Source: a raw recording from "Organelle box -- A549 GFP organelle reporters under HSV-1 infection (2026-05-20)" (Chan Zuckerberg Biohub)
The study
Live A549 human lung adenocarcinoma cells, each well carrying one of eight GFP-tagged organelle markers, are either left uninfected or given mCherry-tagged herpes simplex virus 1 (HSV-1) at MOI 3. They are imaged on a spinning-disk confocal every 3 h.

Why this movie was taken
It is one of 16 fields from infected well C5 with GFP-RAB11A; nine fields of well D5 are the uninfected control. The collection covers many organelles under the same infection; this field was not chosen for what it shows. Four panels of one field: top left, GFP-RAB11A (marker for recycling endosomes), a maximum projection that may not span the cells' whole depth; top right, label-free phase reconstructed from brightfield, one plane; bottom left, viral mCherry, which fills infected cells, one plane; bottom right, Hoechst (DNA), one plane. Eight frames, at 0, 3, 6, 9, 12, 15, 18 and 21 h after virus was added; 0.349 µm per pixel. Contrast is fixed, with gamma 0.7 for fluorescence; the brightest parts can saturate. Bleaching, drift and focus are uncorrected. Cells can move, divide or detach unseen between frames. Fields of one well may overlap and are not independent replicates.

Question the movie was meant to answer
Over 21 h after virus addition, do the RAB11A signal, cell shape, nuclei and viral mCherry change, and if so when and in which cells?

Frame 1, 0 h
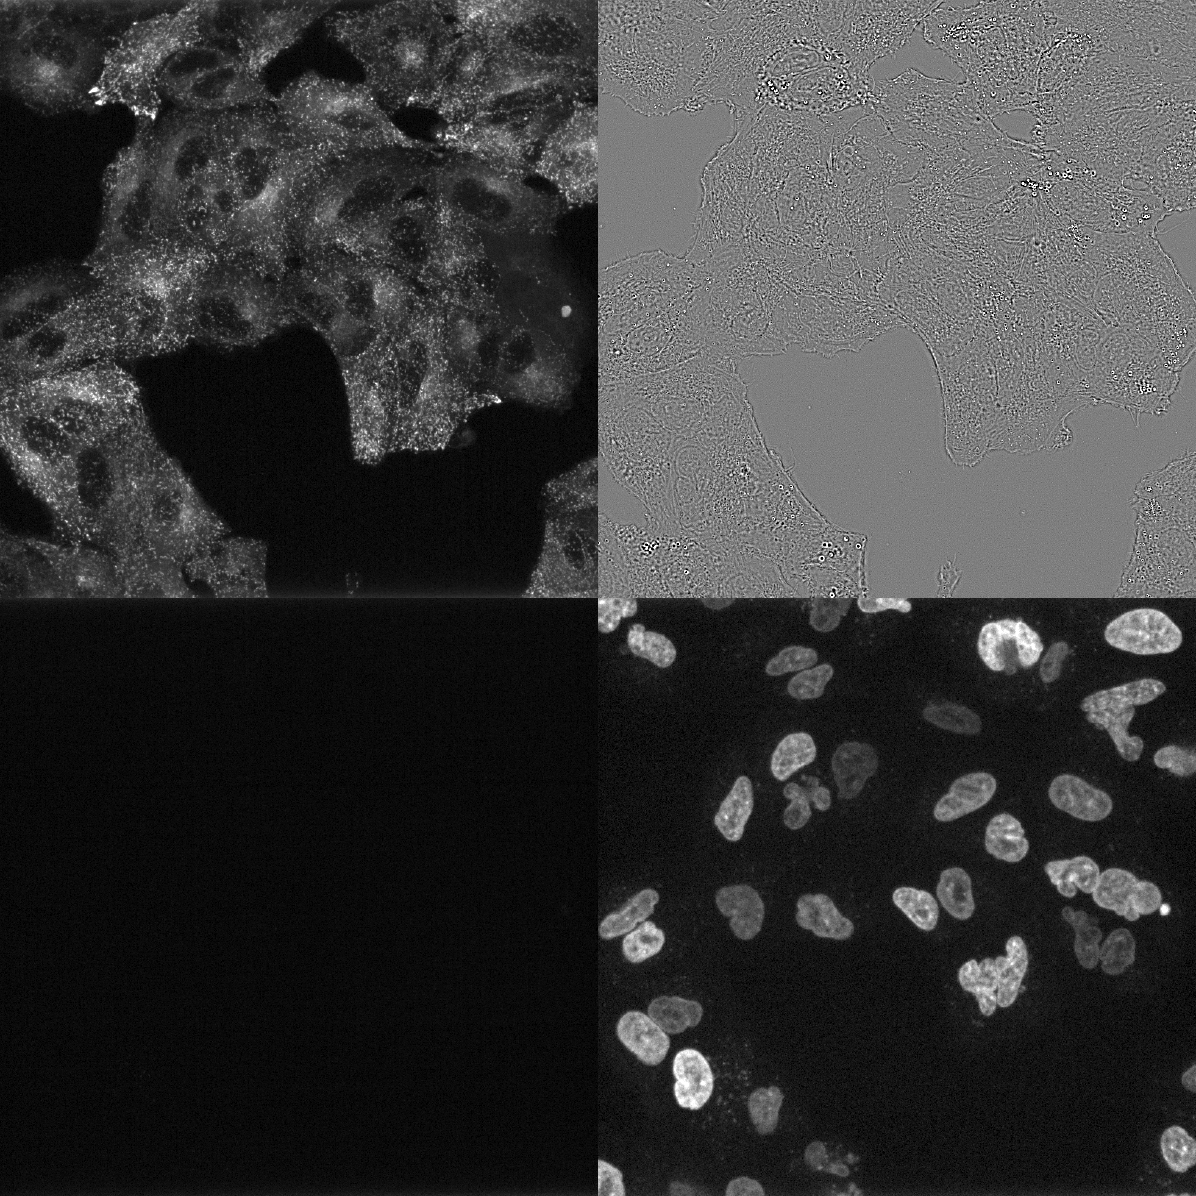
These A549 lung carcinoma cells grow as a flat, cohesive epithelial sheet with open gaps, and they constantly internalise membrane and return it to the surface. RAB11A, a small GTPase, marks the recycling endosomes that carry this cargo along microtubules, from a pericentrosomal store out to the plasma membrane. Here GFP-RAB11A labels scattered puncta throughout the cytoplasm, hazier concentrations beside many nuclei, probably that store, and bright clusters at a few free edges and corners, where recycled membrane may be delivered. Nuclei exclude the marker, and its level differs from cell to cell.

HSV-1 enters, sends its genome to the nucleus and expresses its genes there; in other work, its capsids later acquire envelopes from trans-Golgi or endocytic membranes, and RAB11 has been implicated in that step. The experiment asks whether infection reorganises this compartment, and whether that tracks viral expression.

At virus addition the cells are at baseline. No mCherry rises above background, as expected before viral genes are expressed. The cells are well spread with thin margins. Several nuclei are already lobed or fragmented, and Hoechst intensity varies widely; this is too early to be viral damage, so later nuclear changes must be judged against each cell's starting shape.

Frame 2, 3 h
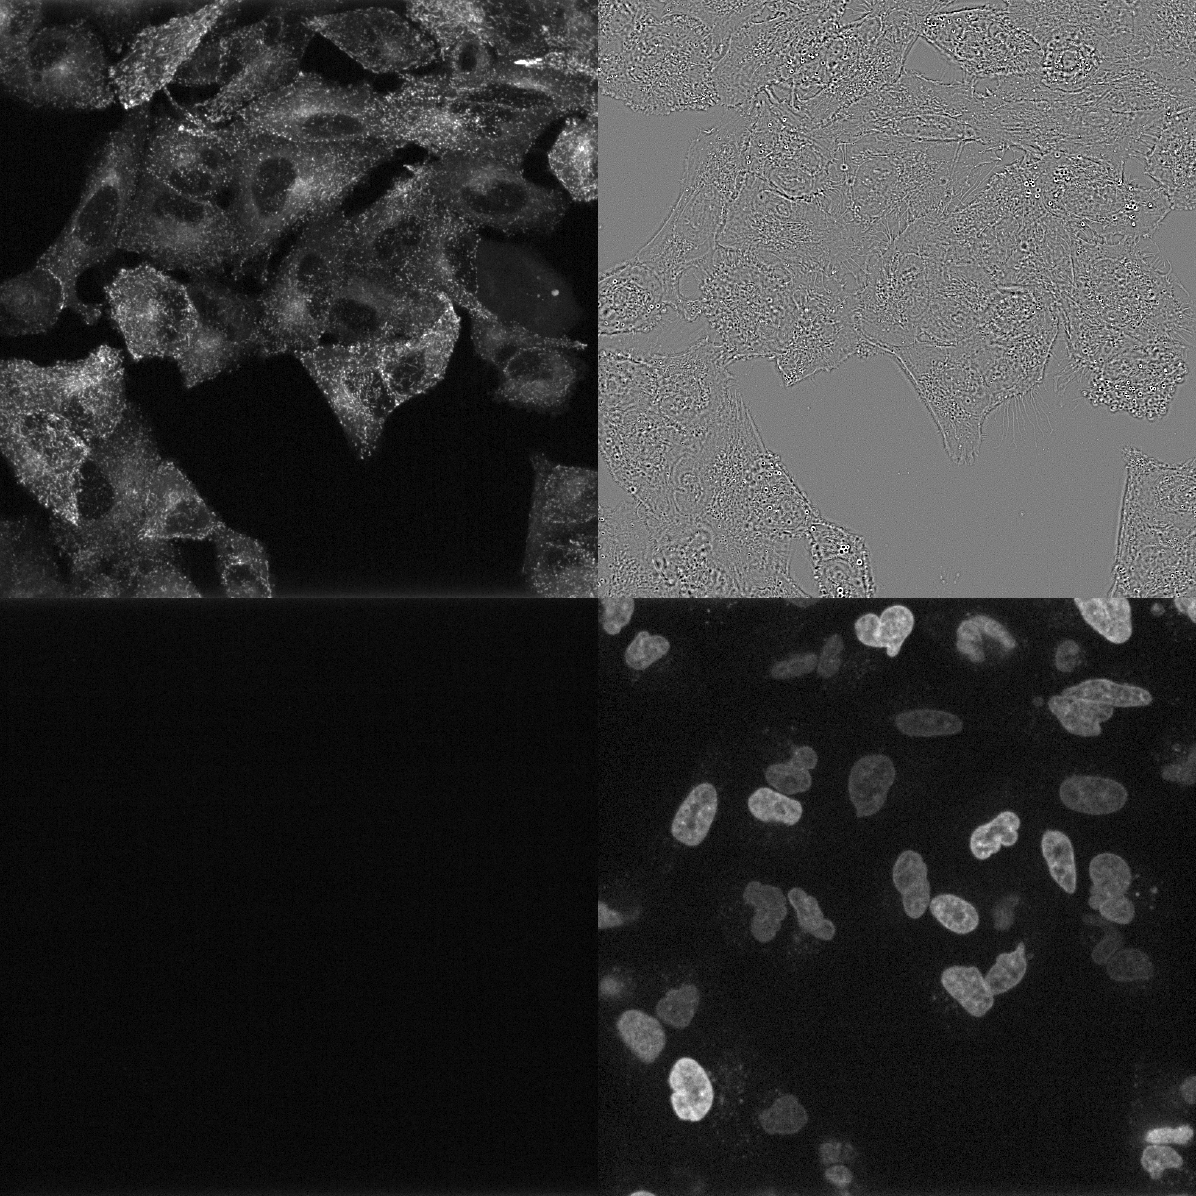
The sheet is loosening before any viral reporter appears: cells draw in their margins, gaps open between neighbours that had been joined, and several cells become narrower or more compact. The loss is still small, since cells cover 73% of the field against 74% at 0 h. Fine retraction fibres left beside the cells projecting into the large gap show that an edge there pulled back while still adhering, probably through actomyosin contraction. In two fields of the uninfected well the gaps instead narrow over these 3 h, so ordinary culture behaviour is a poor explanation; an early effect of infection is more likely, although a difference between wells or in handling is not excluded. mCherry remains at background, which does not exclude entry or early viral expression, since the tagged protein must accumulate and its fluorophore mature.

RAB11A endosomes remain punctate, with perinuclear haze in several cells. Some compact cells look brighter and carry the marker along their borders, perhaps from delivery there or simply because thicker cells stack more signal in projection.

Several nuclei that were deeply lobed now look smoother, so starting shape is a less stable baseline than I suggested. Many are dimmer in Hoechst, which bleaching or focus could explain.

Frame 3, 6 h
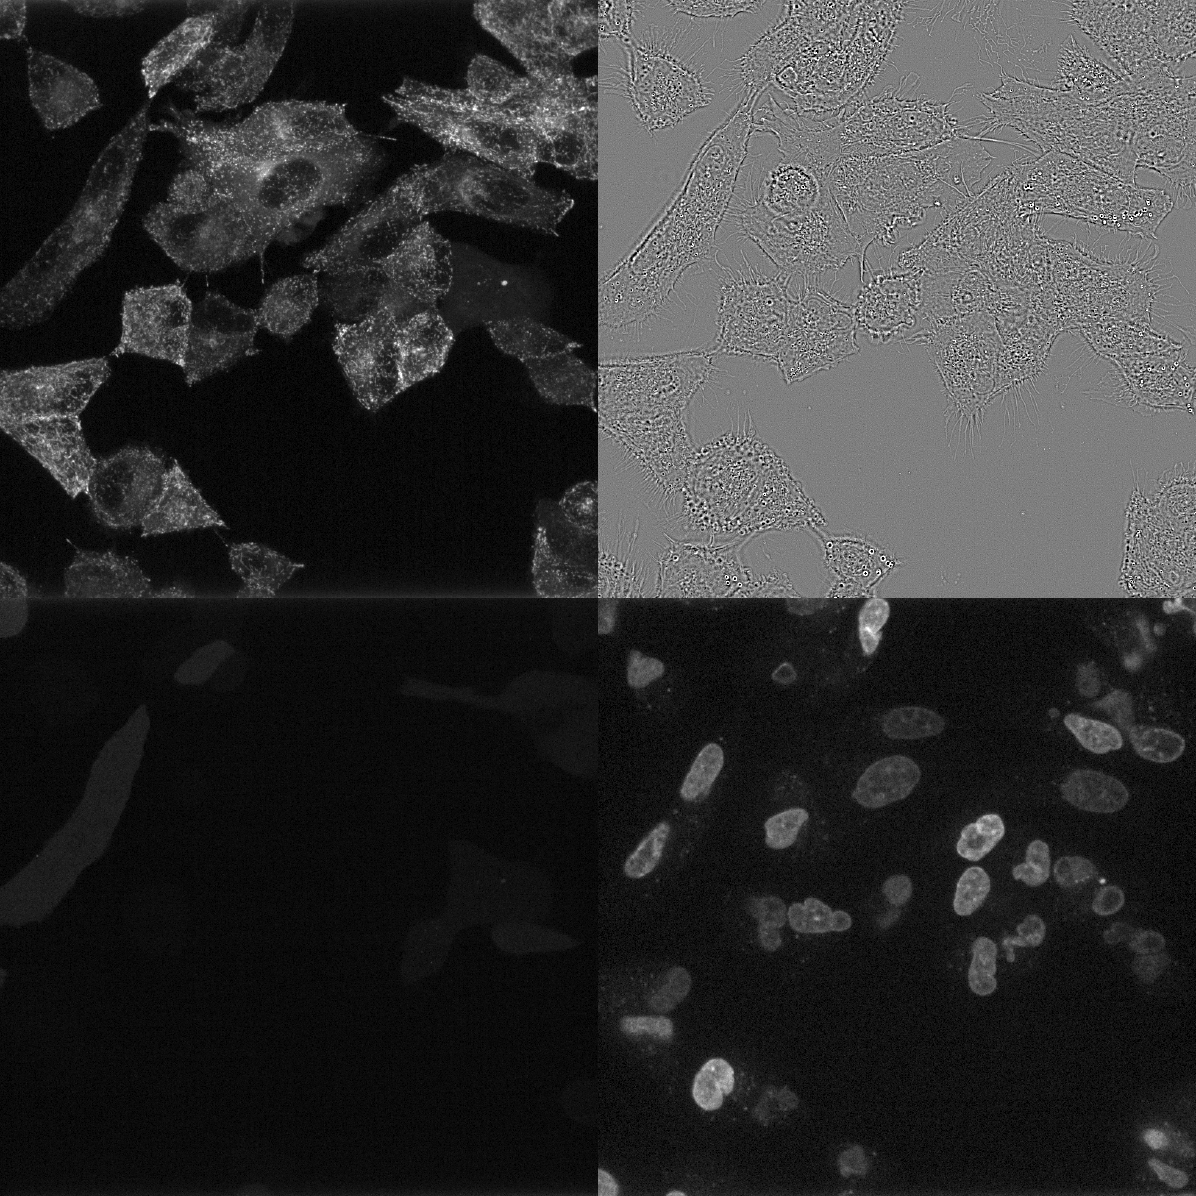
Viral gene expression has become detectable: mCherry faintly fills a few whole cells, including a long spindle-shaped cell, a flat cell with very little GFP-RAB11A, and some in the upper cluster. Most of their neighbours stay near background. This staggered start probably reflects differences in genome dose and in how quickly each cell begins viral transcription.

The sheet meanwhile breaks into small groups and single cells, and the area covered by cells falls from 73% to 55% of the field. Retraction fibres now fringe many edges, including those of mCherry-negative cells, so contraction does not simply follow reporter level. Uninfected cells keep closing their gaps over the same hours, which makes undetected early infection more likely than a general response to the culture conditions.

In the flat RAB11A-poor, mCherry-positive cell, a lobed, fairly even nucleus is replaced by two rounded profiles, at least one with a Hoechst rim and darker centre; a nucleus in the upper-right cluster is also rimmed. Expanding viral replication compartments push chromatin to the nuclear periphery in other work, from about 4 h in Vero cells (PMC6832731), but a changed focal plane could also do this. RAB11A endosomes remain punctate, including in the spindle cell, with brighter borders and corners in compact cells regardless of clear mCherry.

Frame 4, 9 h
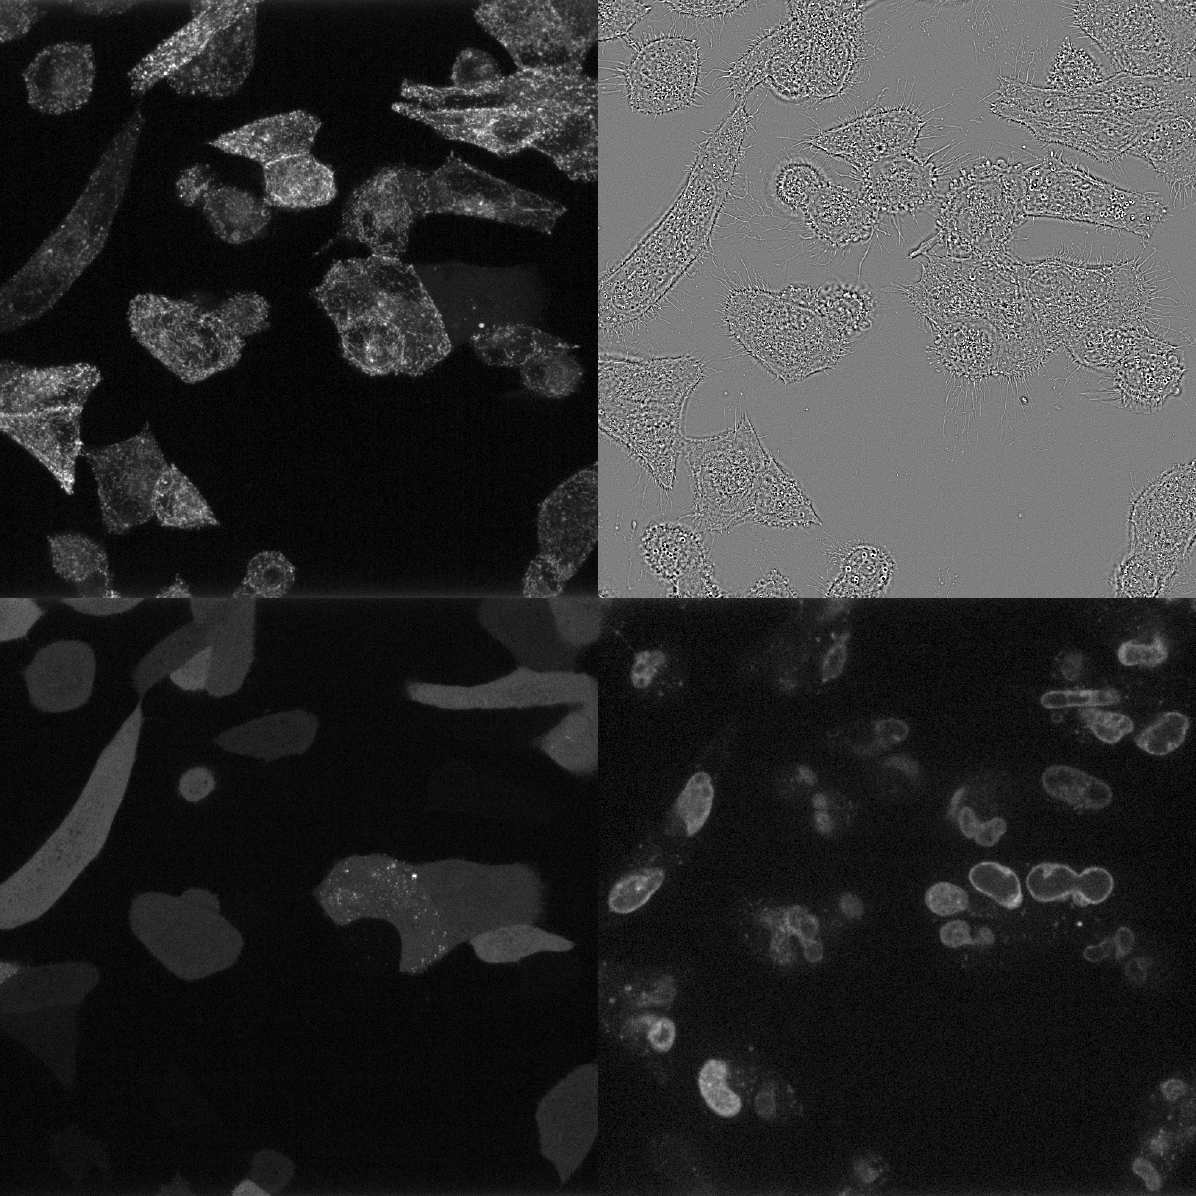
Viral gene expression has spread and strengthened: mCherry is brighter in the spindle cell and now fills many cells that were near background, though a few remain dim. One central cell also carries scattered mCherry puncta. More than half of their area lies over its two nuclei and the rest in the cytoplasm, so some may be viral assemblies forming inside the nucleus and others vesicles or particles outside it; single planes cannot exclude bodies just above or below a nucleus.

Nuclei are being remodelled. In the RAB11A-poor cell and in one of the two nuclei of its punctate neighbour, Hoechst now outlines dark interiors, strengthening my 6 h reading that growing replication compartments push chromatin outward. A kidney-shaped nucleus in a nearly mCherry-negative cell stays evenly filled.

The large spread cells above the centre have given way to small compact ones fringed with retraction fibres, probably by contraction, though exact identities are lost. Some cells still low in mCherry also round up.

In compact cells, RAB11A looks more thread-like and reticular, perhaps from tubulating or microtubule-aligned endosomes, or from crowding in projection. A low-mCherry elongated cell shows threads too, so this does not yet track reporter level.

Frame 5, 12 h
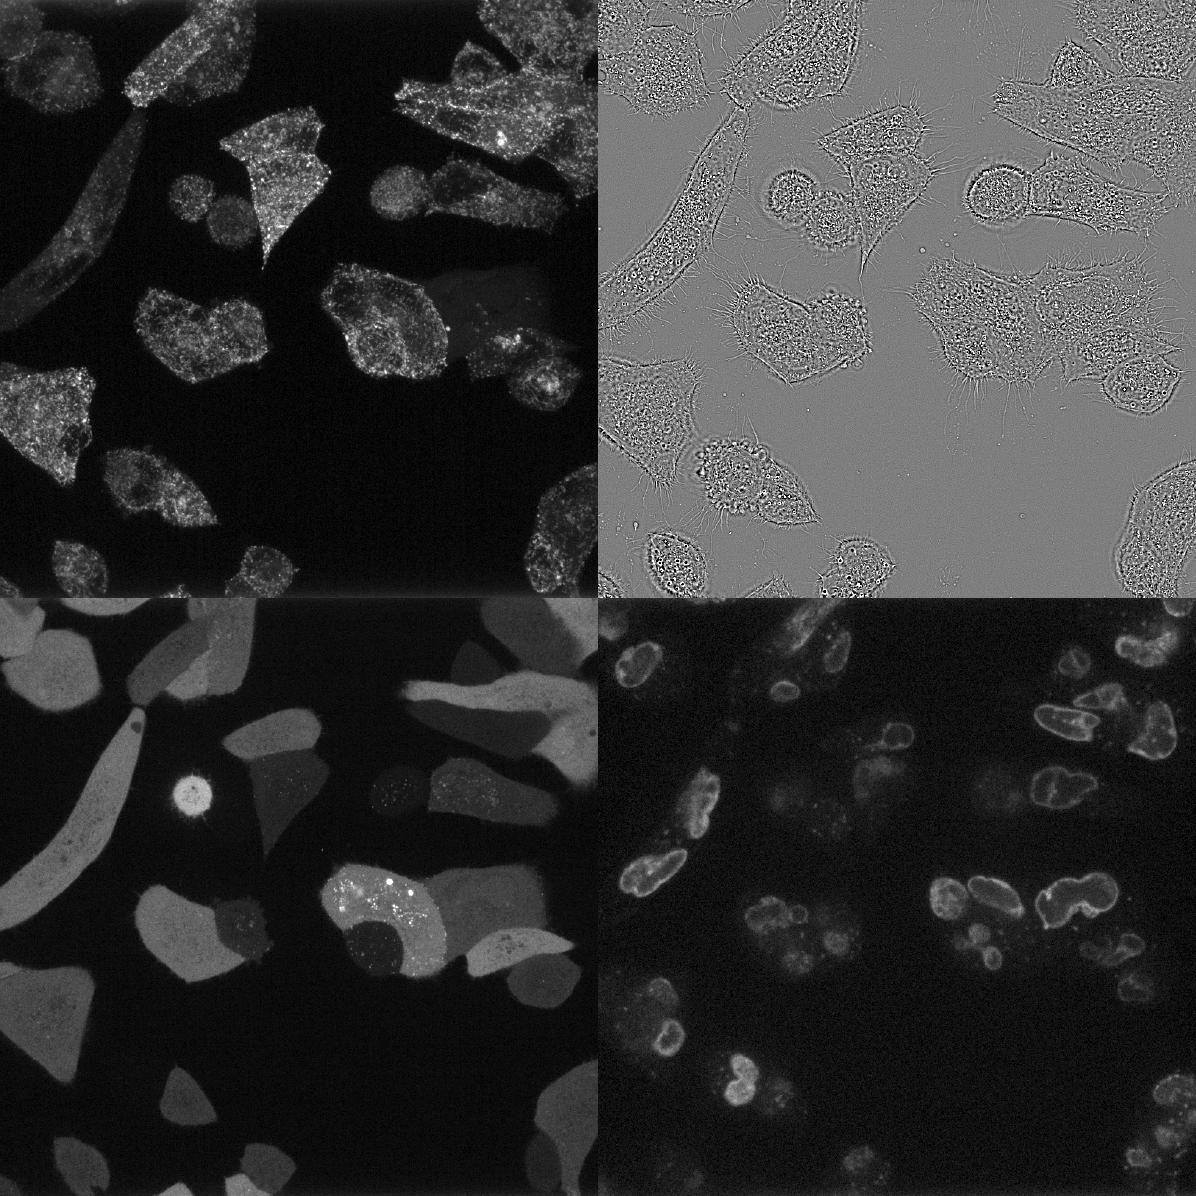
Viral gene expression now reaches nearly every cell, and mCherry climbs within cells that were already positive, most sharply in a small rounded cell; the small sphere beside it and the blebbing cell described below still show none clearly. Nuclear remodelling follows this rise in the elongated cell right of centre: it was nearly mCherry-negative at 9 h with a more filled nucleus, and now carries reporter and a Hoechst rim around a darker interior, as expected if a replication compartment is displacing chromatin.

The central cell's mCherry puncta have become larger clusters, the largest of them over its nuclei, and fainter puncta appear in several dim cells, some of them over the elongated cell's nucleus. A nuclear position would fit viral assemblies better than particles and debris taken up from neighbours, which could still explain puncta in the cytoplasm.

Shape responses diverge: one central cell rounds into a sphere, while a compact one spreads into a tapered triangle, so contraction is not one-way. The still mCherry-negative cell blebs around a compact, evenly filled nucleus, possibly stressed or dying without detectable expression.

RAB11A gathers into bright patches in a few cells at the right, probably clustered endosomes, but remains punctate or reticular in most.

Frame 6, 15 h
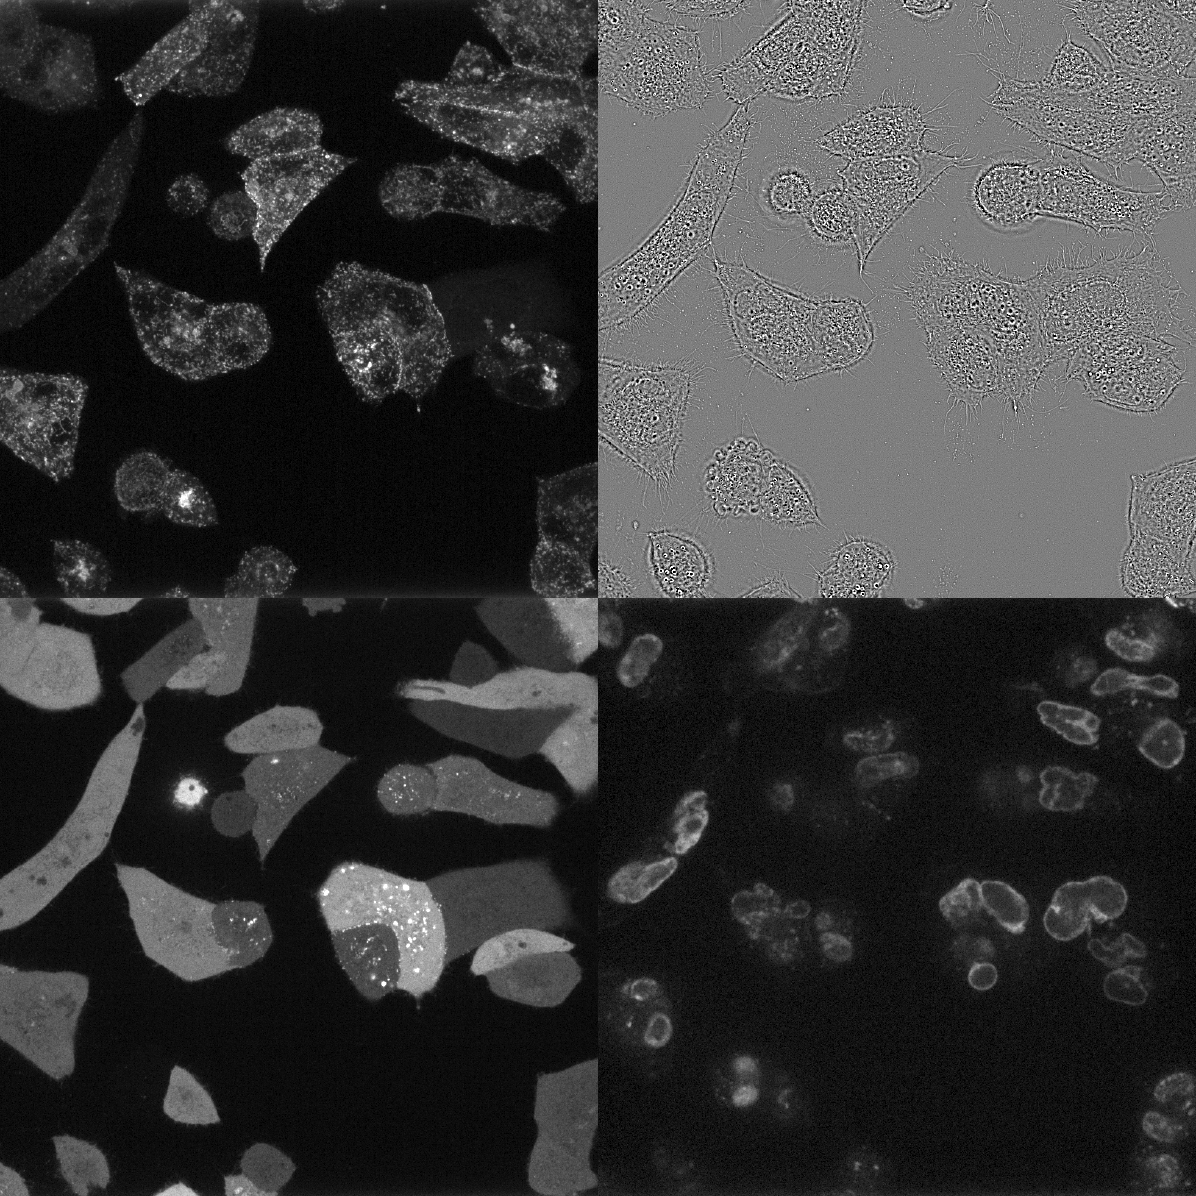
Infection is moving into a later phase in which the mCherry-tagged product gathers into bodies as well as filling cells. Puncta become more numerous and brighter in the central cell, the dimmer cell nested against it, the triangular cell and the rounded-elongated pair to its right. Some are cytoplasmic, but the brightest in the triangular cell and the roundest in the nested cell lie over nuclei. Growth there alongside rising diffuse reporter favours assembly of a viral product inside the nucleus; lysosomes holding acid-resistant mCherry could explain only the cytoplasmic ones. The small sphere touching the triangular cell, still dark at 12 h, now fills with mCherry.

RAB11A endosomes now cluster tightly in more cells, including the tapered neighbour of the blebbing cell and, more loosely, the nested cell, while the marker elsewhere in the cells begins to dim. They probably collect near the microtubule-organising centre through altered transport or membrane traffic. The tapered cell has this cluster without obvious mCherry puncta, while the puncta-rich central cell lacks an equally compact one, so the two changes need not be coupled.

The brightest small rounded cell presents a smaller, more irregular section around an enlarging vacuole-like space, perhaps deteriorating. Contraction is not universal: the left-central cell extends a pointed process. The blebbing cell shows at most a trace of mCherry.

